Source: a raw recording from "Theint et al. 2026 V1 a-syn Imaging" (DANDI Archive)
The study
The authors inject primary visual cortex (V1) of Thy1-jRGECO1a mice with alpha-synuclein pre-formed fibrils, which seed aggregates, or a control solution, and image the awake mice through a cranial window over the following months. They ask how cortical alpha-synuclein pathology affects spontaneous and visually evoked activity.

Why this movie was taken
It is one of many recordings, not chosen for what it shows. Mouse 408, awake and head-fixed, 5 months after injection; fibril or control is not stated. Two-photon imaging of upper V1, 63 µm deep. jRGECO1a brightens when neurons and their processes fire; it does not report aggregates. Left: fluorescence. Right: dF/F in the same field, against each pixel's 30th percentile, 0% (black) to +60% (white), smoothed; faint flickering grain is photon noise. Gratings in one of 8 directions were shown to the opposite eye for 1 s, with 3 s gray between; onsets and directions are not in the file. The clip is 600 of 1500 raw frames (10 Hz), averaged by four: 150 frames, 0.4 s apart, 0 to 59.6 s. Pixels 1.1 µm. Frames were rigidly aligned; motion in depth and bleaching are uncorrected.

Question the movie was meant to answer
What activity, if any, appears in neurons and their processes while gratings are shown, where and when?

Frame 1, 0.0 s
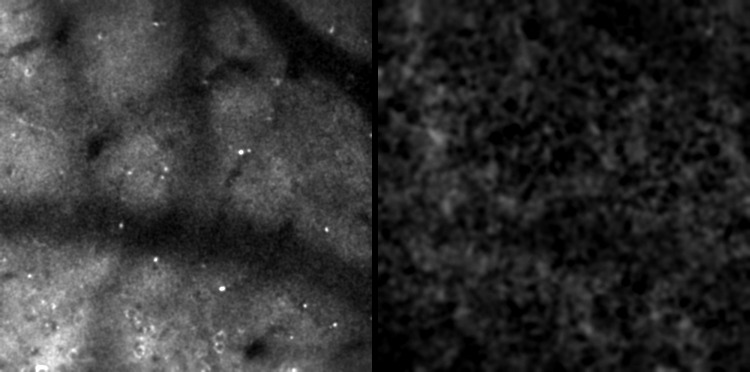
This is the top of visual cortex, probably layer 1: at 63 µm the field is mostly neuropil, a felt of fine dendrites and axons too thin to resolve one by one, with few recognizable cell bodies. In Thy1 lines the indicator is carried mainly by pyramidal neurons, so much of this haze is probably apical tufts of layer 2/3 and layer 5 cells, plus local axons. Blood vessels carry no indicator, so the broad dark bands crossing the field are vessels, in plane or shading the tissue from above. The steady bright specks are probably indicator stored in lysosomes, where jRGECO1a accumulates in mouse cortex [PMC4846379]; they cannot be read as synuclein aggregates. The small dark-centred rings below the large vessel could instead be cell bodies, because this indicator is kept out of the nucleus.

When a neuron fires, calcium enters through voltage-gated channels, binds jRGECO1a and brightens it within tens of milliseconds. In Thy1-jRGECO1a lines the signal then halved in about 110-180 ms, against 390 ms after viral expression [PMC6181368]. Gratings should drive direction-tuned cells, while arousal and running can recruit the whole network; the recording asks whether either happens here.

At this moment the network is near rest. dF/F is low almost everywhere, with only a slight rise in the neuropil toward the left and one short, wedge-shaped spot above the large vessel, perhaps a weakly active dendrite, barely above noise.

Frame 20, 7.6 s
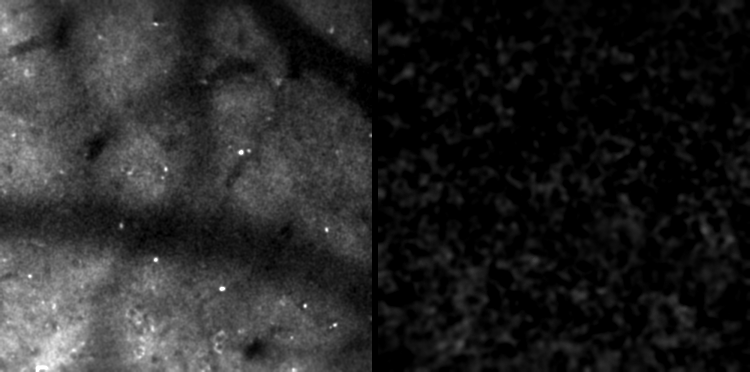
Single cells or thick dendrites fire brief bursts while the neuropil fluctuates weakly around them. At 2.4 s a compact structure at the left edge reaches about 90% dF/F, stays there at 2.8 s, then falls to 33, 16 and 9% over the next 1.2 s. Rather than blinking off, it decays with a half-time near 0.3 s, as expected while calcium is pumped out and released from jRGECO1a.

At 2.8 s a second site, below the large vessel, peaks near 70% and fades at a similar rate. A bright spot a little farther along, beside a cluster of small rings, brightens over the same two frames. These sites share neither onset nor decay exactly, and the steady specks and vessels around them do not change, so calcium in separate structures explains them better than brain movement.

The neuropil does not simply quieten. It dips at 1.6 and 3.6 s, and its strongest rise, at 6.0 s, is centred below the vessel on the left, where it averages about 13%, before sinking to near baseline by 7.2 s. Dendrites and axons there could be sharing a weak local input. About two gratings should have fallen in this window, but one rise cannot be assigned to either.

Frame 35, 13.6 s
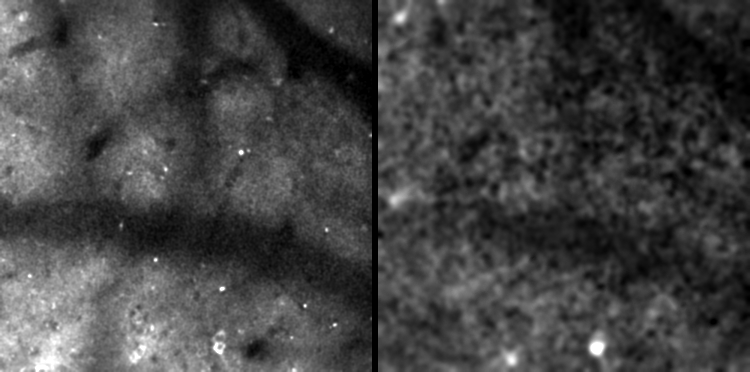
The neuropil swings from its quietest point so far into its steepest shared rise. At 10.4 s dF/F falls to baseline almost everywhere; a first wave lifts it at 12.0 s, more below the large vessel, and after a partial fall it more than doubles between 13.2 and 13.6 s on both sides of the vessel. Many dendrites and axons are probably loading calcium together, from a grating or from arousal or running; neither can be assigned without their timing.

On top of this, two dark-centred ringed structures below the vessel light around their whole rims, one exceeding 80% dF/F and the other about 65%. That is how a firing cell body looks when the indicator is excluded from its nucleus. A site at the left edge, already up at 12.8 s, strengthens too.

Small dark holes appear in dF/F at 13.6 s, but they need not mean movement: stored indicator cannot follow calcium, so steady specks stay level while the neuropil around them rises by about 14%. A small shift of the tissue cannot be excluded, yet the fine structure above the vessel is little changed.

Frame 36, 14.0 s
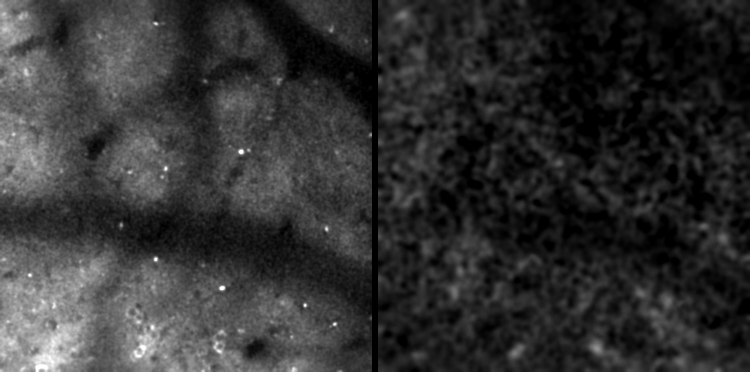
The field-wide rise is fading as jRGECO1a releases calcium. In 0.4 s the neuropil on both sides of the large vessel loses about half of its increase. The bright ringed structure below the vessel drops from above 80% to about 38%, its ringed neighbour falls further, from 65 to 16%, and the left-edge site fades with them.

This speed does not argue against neurons. In Thy1-jRGECO1a lines the signal halved within 110-180 ms of the last response [PMC6181368], so a drop by half in 0.4 s is, if anything, slow, and leaves room for continued firing or residual calcium. The two ringed structures also lose their signal at different rates, which fits separate cells clearing their own calcium better than one shared return of the brain to its earlier depth. A small movement alongside remains possible.

Faint patches stay raised on both sides of the vessel, perhaps residual calcium in dendrites and axons. The network was probably recruited together for less than a second, whether by a grating or by a change in arousal.

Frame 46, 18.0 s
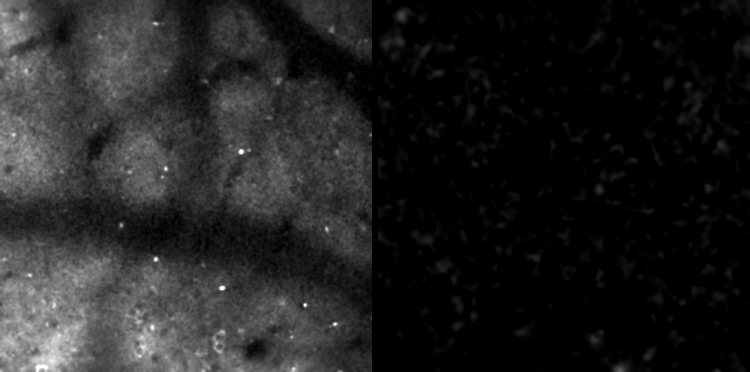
The neuropil goes back toward rest, is recruited once more, and falls quiet again. After 14.0 s the shared signal fades for about another second, while one ringed structure below the large vessel stays near 40% to 14.4 s, longer than its neighbour, as if that cell kept firing or cleared calcium more slowly. Neuropil toward the left lifts faintly at 16.0 s, with one small spot there gone by 16.8 s; this is barely above noise.

At 17.6 s a broad rise appears within a single frame on both sides of the vessel, about half as strong as that at 13.6 s, and by 18.0 s jRGECO1a is as quiet as at 10.4 s. An indicator that halves in under 0.2 s in this kind of mouse can follow so brief a shared event, so dendrites and axons probably received a short common input, although a one-frame shift of the tissue is also possible.

The rise comes 4.0 s after the previous one, one grating period. A visual response is therefore a reasonable guess, but two events cannot show it. A ringed structure brightens only weakly with it.

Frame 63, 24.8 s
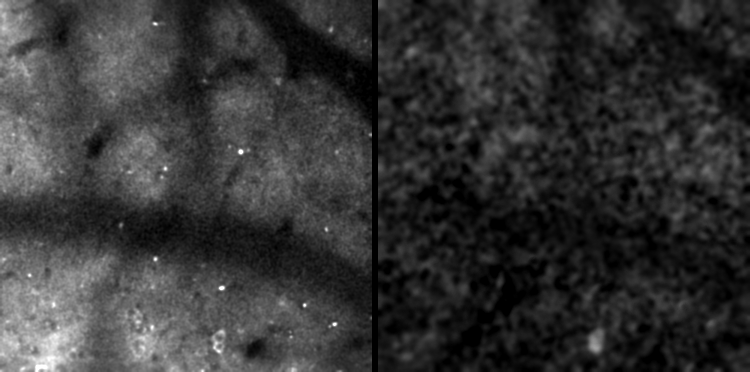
Two touching ringed structures below the large vessel fire in turn while the neuropil makes two weak waves. The upper ring brightens at 22.4 s, is dim by 23.2 s, and then reaches about 70% dF/F at 24.0 s, when the neuropil is low. By 24.8 s it is fading and the lower ring is brighter. In the fluorescence each lights around its rim and keeps a dark centre, so these are probably two cell bodies with indicator-free nuclei, each admitting calcium in its own bursts. Whole-field movement would not switch one ring and then the other.

The neuropil stays near baseline to 20.8 s, rises broadly but weakly at 21.6-22.4 s, with more of it toward the left, and sinks almost to baseline by 23.2 s. It climbs again to 24.8 s, mainly above the vessel. Weak shared input to dendrites and axons could do this. The first wave comes 4.0 s after the brief rise at 17.6 s and the second 3.2 s later, roughly grating-like, but too few and too uneven here to call a visual response.

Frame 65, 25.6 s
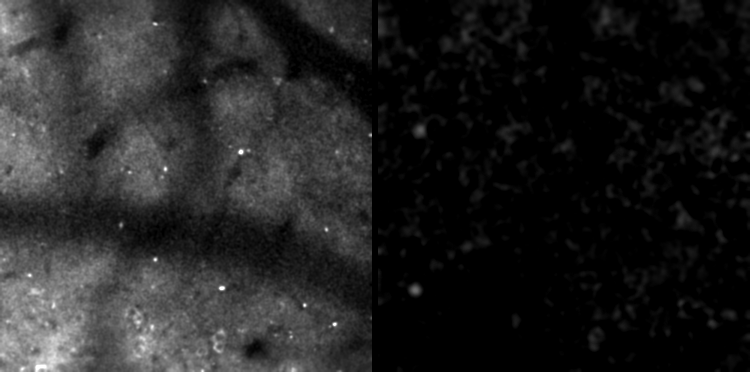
The weak wave of shared activity ends, and the neuropil returns to rest. At 25.2 s jRGECO1a is still up in patches, mainly above the large vessel; by 25.6 s most of the field is at or below baseline, darkest below the vessel toward the left. The dendrites and axons could simply have stopped receiving common input together, because the indicator halves in less than 0.2 s in Thy1-jRGECO1a mice [PMC6181368], and the tissue's fine structure is unchanged as the signal goes. No brain movement is needed to explain the fall.

Two compact spots remain on the left, one on each side of the vessel. The lower was already up at 24.4 s, so it did not appear with the fall; the dark surroundings only make it stand out. It could be a small active process, although stored indicator nearby makes this uncertain.

The ringed pair fades with the neuropil, from about 35% at 25.2 s to a faint trace. Coming at the end of successive bursts in the two rings, this looks like calcium being cleared from two cells.

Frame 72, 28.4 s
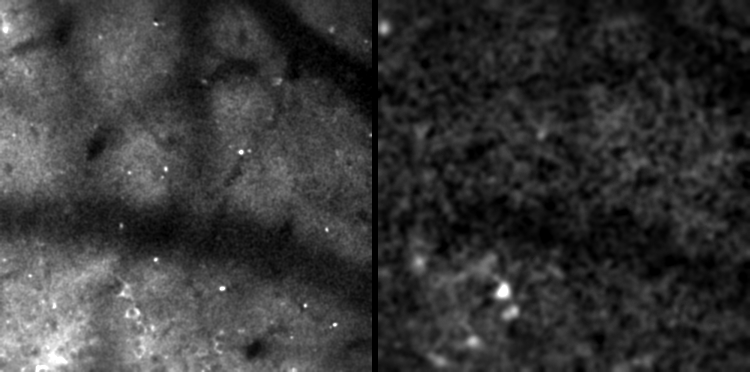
The neuropil below the large vessel becomes active in a local patch toward the left, where dendrites or axons are probably firing. jRGECO1a rises faintly there at 26.0 s, and at 26.4 s thread-like processes and several spots light together, including a compact site toward the lower left near 70% dF/F and a wedge-shaped structure near 50%. Most fades by 27.2 s, but the compact site stays up throughout. By 28.0 s a branching process is lit and clear in the fluorescence, together with a left-edge site above the vessel and a spot near the vessel's lower border.

At 28.4 s the wedge reaches almost 90%. Thin processes run from its corners, so it is probably a small neuron's cell body or a dendritic branch point, and a dark-centred ringed structure beside it lights around its rim, as a firing cell body would. The branching process is already dimming, so activity moves between structures within 0.4 s.

The field also rises at 28.4 s, but the rings farther right stay sharp and the specks keep their place, so movement is a poor explanation. The two local episodes lie under 2 s apart, too close for each to follow its own grating onset.

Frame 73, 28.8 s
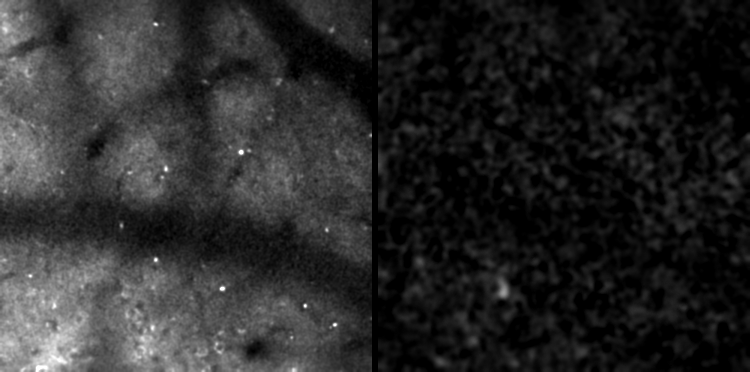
The burst in the local patch below the large vessel is over, and its calcium is being cleared. In 0.4 s the wedge-shaped structure falls from almost 90% dF/F to about 40%, still visible as a curved remnant, while the ringed structure beside it drops nearly to baseline. The branching process, already dimming, and the left-edge site above the vessel, now near 15%, go on fading, and the neuropil on both sides sinks with them.

This is an ordinary rate for jRGECO1a, which halved within 110-180 ms in cells of Thy1 mice [PMC6181368]. The fluorescence supports calcium over movement: specks, vessel branches and the rings farther right look the same in both frames, while the wedge and its neighbouring ring alone lose their brightness.

A wedge, a ring and thin processes within a few tens of micrometres were therefore active within about half a second of one another. They could be neighbouring cells and axons sharing an input, or parts of the same arbor; their connections cannot be seen. The broad neuropil rise that came with them was weak and may be common input reaching the whole field.

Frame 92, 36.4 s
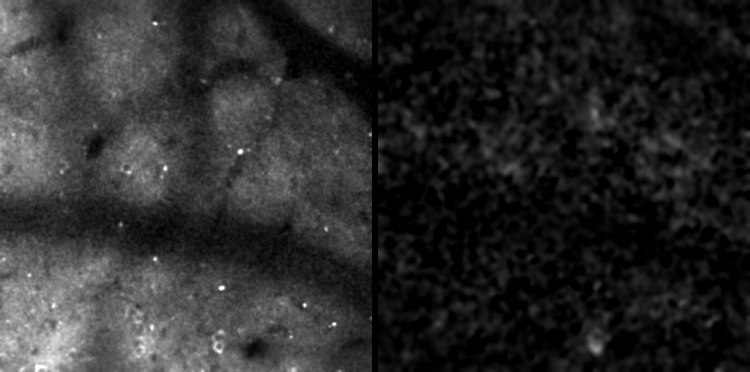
The local circuit below the large vessel fires again in nearly the same order as 3.6 s before. At 31.6 s the left-edge site, the spot near the vessel's lower border and the same branching process light together; at 32.0 s they fade as the wedge-shaped structure reaches about 75% dF/F, and by 32.8 s all are dark. The same outlines returning in the same sequence, while the neuropil elsewhere stays low, strongly favour calcium in connected or commonly driven neurons. The interval is near one grating period, so a visual trigger is possible but unproven.

The two touching rings keep firing separately: the upper at 31.2 s, the lower at 33.6 s, the upper at 34.8 s and the lower at 36.4 s, each reaching about 40% along its own rim. Two neighbouring cells with independent bursts explain this best. A compact site farther right, near the lower edge, is bright at 30.0 s alone.

The neuropil rises weakly and broadly at 33.6 and 36.0 s, falling close to baseline at 30.4, 32.8 and 35.2 s. Dendrites and axons could be receiving weak shared input, without a cycle that can be read from these few waves.

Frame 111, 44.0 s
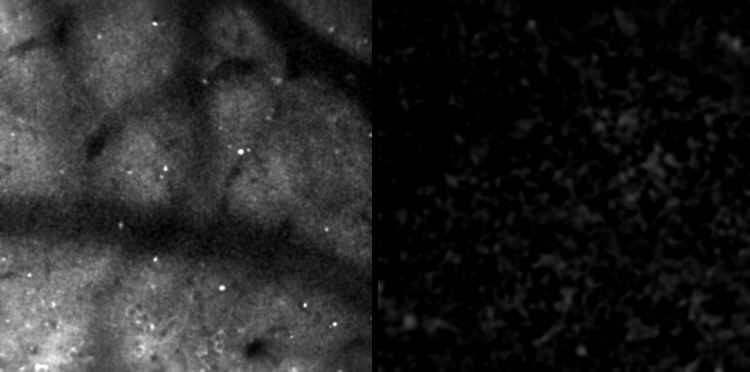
The neuropil sinks to one of its quietest states and then moves through one more weak, uneven cycle, with no strong shared response. From 37.2 to 38.0 s jRGECO1a is at baseline almost everywhere, lowest at 38.0 s, and both touching rings below the large vessel are silent; the lower one flickers weakly at 38.4 s. The neuropil rises faintly at 38.8-40.4 s, and at 41.6 s the rise is broadest, strongest toward the left on both sides of the vessel. It wanes by 43.6 s, leaving faint signal mainly on the right at 44.0 s. This fading over about two seconds is longer than the indicator needs, so it fits weak input to dendrites and axons that tapers off, though slow depth drift is just as possible.

Compact sites below the vessel brighten at different places at 39.6-40.0, 42.0 and 42.8 s, the last two clearest and both gone by 44.0 s. Because they do not rise together, brief local calcium in separate processes is plausible. By contrast, a spot above the vessel at 38.8 s lies over a steady speck, so refocused stored indicator is likelier. About two gratings should have fallen here.

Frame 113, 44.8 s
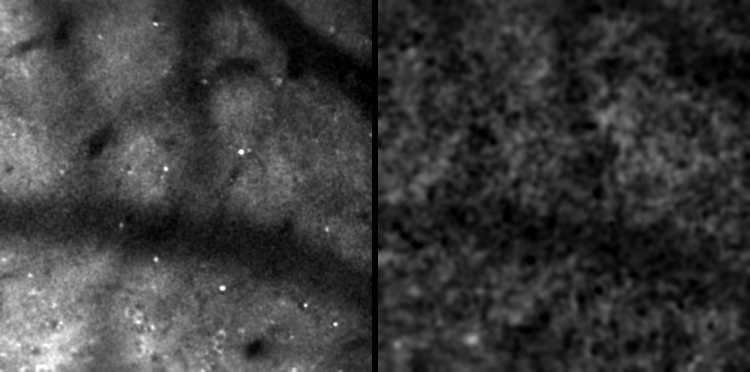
The neuropil is probably entering another shared rise, broader than the weak wave that faded by 44.0 s. jRGECO1a increases faintly at 44.4 s, mostly on the right, and by 44.8 s it is moderately up on both sides of the large vessel, more strongly above it. Many dendrites and axons could be loading calcium from common input, such as arousal or a grating, but without onsets neither can be assigned. A rise built over two frames is easy for this indicator to follow.

Small dark holes appear in dF/F at 44.8 s, as at 13.6 s. Stored indicator does not respond to calcium, so such holes are expected wherever a steady speck sits in rising neuropil and are no sign of movement in themselves. The fine structure above the vessel is unchanged so far, although a depth shift too small to show there cannot be excluded.

Two compact spots on the left above the vessel at 44.4 s are lost in the brighter neuropil at 44.8 s, so they are weak evidence for firing. A site toward the lower left, one of those active around 26-28 s, lasts through both frames and reaches about 40%, making renewed local calcium there plausible. The ringed pair does not brighten strongly.

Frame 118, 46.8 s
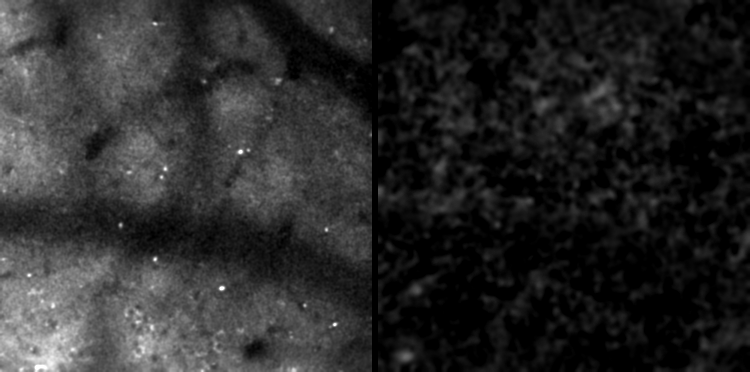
The neuropil completes its shared rise and returns toward rest, and the tissue or its vessels are left slightly displaced. At 45.2 s jRGECO1a is up widely, by about 14%, more above the large vessel; half is gone by 45.6 s, a plain level persists to 46.4 s, and most has faded by 46.8 s. The first fall is no faster than this indicator allows in Thy1 mice [PMC6181368], and the plateau fits continued activity in dendrites and axons.

Structure changes as well. Curved bands brighten along the borders between tissue and vessel shadow at 45.2 s, and the large vessel's dark band then stays about 1 µm from where it was. One neuropil patch between the vessels on the right remains raised through 46.8 s. Tissue movement or a change in vessel calibre probably contributes to this lasting part.

A ringed structure below the large vessel flashes to about 60% at 45.2 s, also in the fluorescence, and decays through 28% to 12% by 46.0 s, as a firing cell should. A compact site on the left above the vessel flashes at 46.4 s after the peak has passed; brief local calcium is plausible there too.

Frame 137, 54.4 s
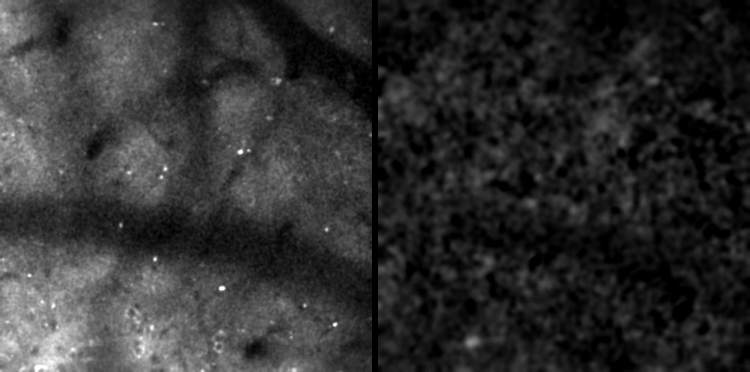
The strongest event is local: the left-edge structure that burst at 2.4 s bursts again while the neuropil is quiet. It starts at 47.2 s, peaks near 90% dF/F at 47.6 s, holds at 48.0 s, then falls to 44, 21 and 8% by 49.2 s. A rise over two frames and a smooth decay with a half-time near 0.4 s fit a burst in a cell body or thick dendrite and the clearance that follows; a sideways shift would not usually have this shape.

The neuropil makes weak, broad rises at 48.4, 50.0 and 54.4-54.8 s and falls close to baseline at 52.0 and 53.6 s. Dendrites and axons could be receiving weak shared input, with slow depth drift as an alternative. About two gratings should have fallen here without a strong response.

A small site left of the ringed pair below the large vessel lights at 51.6 s, close to 60%, with a halo of raised neuropil around it, and decays to 26% and 11% over the next 0.8 s. It returns at 54.4 s. This is the lower-left site active at 26.4 and 44.8 s, so repeated calcium entry in one small cell or process is well supported.

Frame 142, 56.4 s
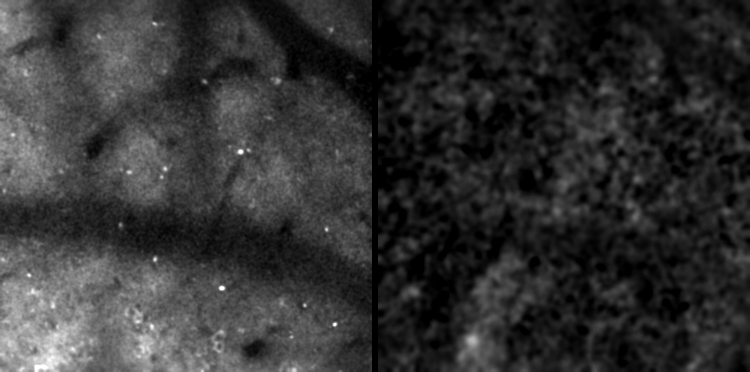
The neuropil falls to its quiet state and then starts to rise again, this time from a local strip. The faint shared signal at 54.8 s drops by 55.2 s and is almost gone by 55.6 s, no faster than calcium clears from jRGECO1a in Thy1 mice. A compact spot at the lower border of the large vessel lights only at 54.8 s; it could be a brief local event, but one frame is weak evidence.

At 56.0 s an oblique strip below the vessel, left of the ringed pair, rises while its surroundings stay at baseline. By 56.4 s it is stronger and longer, and the neuropil above the vessel is up too, more to the right. Local dendrites and axons could be active first, then joined by wider input. However, the strip follows a dim, vessel-like shadow that becomes about 15% brighter relative to nearby tissue, so a vessel narrowing or shifting could also let more light through.

The small site seen at 51.6 and 54.4 s persists to 54.8 s, dims, and is bright again at 56.4 s. Repeated calcium entry remains plausible, but it lies in the strip, so the two are not independent.

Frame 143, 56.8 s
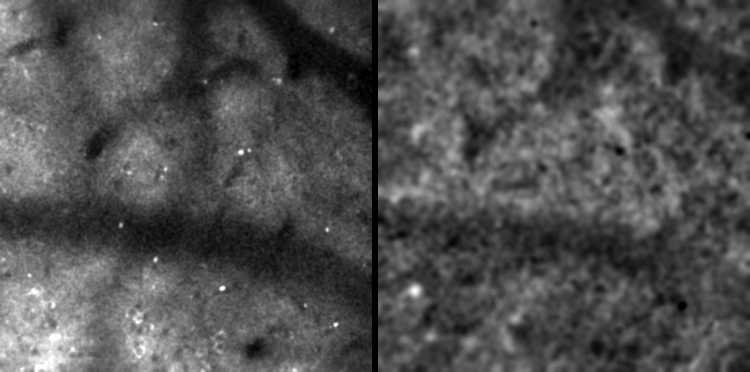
The neuropil jumps into its strongest shared rise so far, by almost 20% within 0.4 s. jRGECO1a brightens on both sides of the large vessel, more above it, while the vessel band stays darker. Many dendrites and axons loading calcium together could do this, since the indicator rises fast enough; arousal, running or a grating could drive it, but none can be assigned.

The tissue has also moved or its vessels have changed. Fine structure above the large vessel matches its usual pattern less well than at any earlier rise, small vessels there change outline, and a brighter rim runs along the large vessel's upper border on the left. The small dark holes in dF/F are not part of this evidence: they sit on stored-indicator specks, which on average do not dim but fail to rise with the calcium around them. How the signal divides between firing and movement is not clear.

A compact spot below the vessel on the left reaches about 60% and is clear in the fluorescence; it could be a firing cell or one brought into focus. The oblique strip is lost in the wider rise, and its small site is fading, so whether local activity came first stays open.

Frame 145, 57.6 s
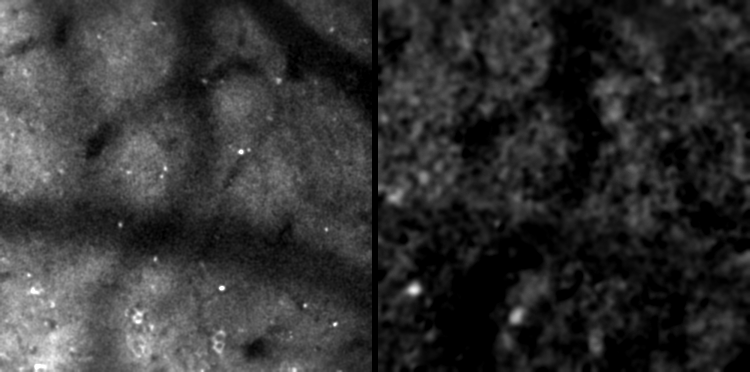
The neuropil holds its shared rise for one more frame, then loses about two thirds of it. At 57.2 s jRGECO1a is still up, most on the left above the large vessel, but a shadowed strip below it is already falling; by 57.6 s only faint patches remain, mainly above the vessel. Calcium clearance in this fast line can account for that fall. The tissue's fine structure has not recovered, so the brain did not simply move back to its earlier depth.

The shadowed strips now darken: the oblique one, brighter than usual at 56.4 s, is about 10% below its normal ratio to nearby tissue at 57.6 s. Vessels widening about a second after broad neural activity would do this; in awake mice, running raises pyramidal calcium and dilates cortical arteries [PMC7556878]. Running was not recorded here, and a shift of the tissue could mimic it.

The compact site on the left below the vessel peaks near 80% at 57.2 s and is still near 60% as the neuropil fades, so local calcium is plausible, though it lies close to steady specks. A ringed structure to its right brightens progressively to 57.6 s, perhaps firing or refocusing. Two sites along the upper vessel border are strongest at 57.2 s and are weaker evidence.

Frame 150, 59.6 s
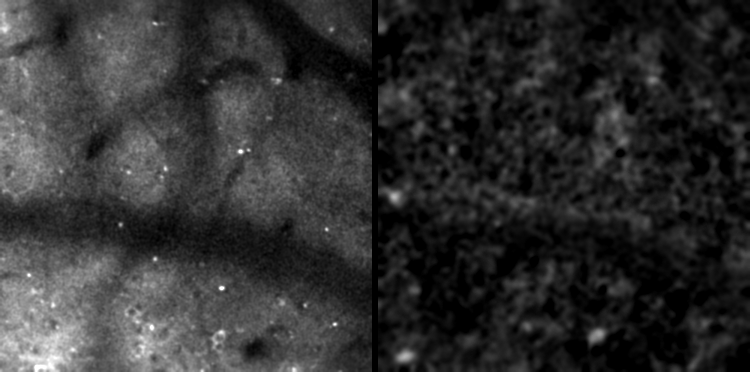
The neuropil does not fully settle. After its steep fall jRGECO1a levels off about 7% up, most above the large vessel on the left, through 59.2 s, and is only a little lower at 59.6 s. Meanwhile the shadowed strips, darkest at 57.6-58.0 s, refill over about 1.5 s. That refilling fits vessels regaining their calibre. The lingering signal could be continued activity, but the fine structure stays changed and the large vessel's dark band remains displaced by a few micrometres, so tissue movement probably contributes.

The compact site on the left below the vessel decays to about 25% by 58.0 s and partly recovers at 58.8-59.2 s, as repeated calcium entry would. A site above the vessel is bright at 58.0 and 58.8 s, and a left-edge site strengthens at 59.2 s and persists; both also rose with the shared peak, so firing and refocusing are hard to separate. At 59.6 s the upper of the two touching rings brightens to about 36% while the lower stays dark, so that cell is probably firing.

Across the minute, the neuropil above the large vessel carries a weak 4 s rhythm, the grating period, absent below it on the left. A modest visual response there is likely, beside sparse firing of single cells.

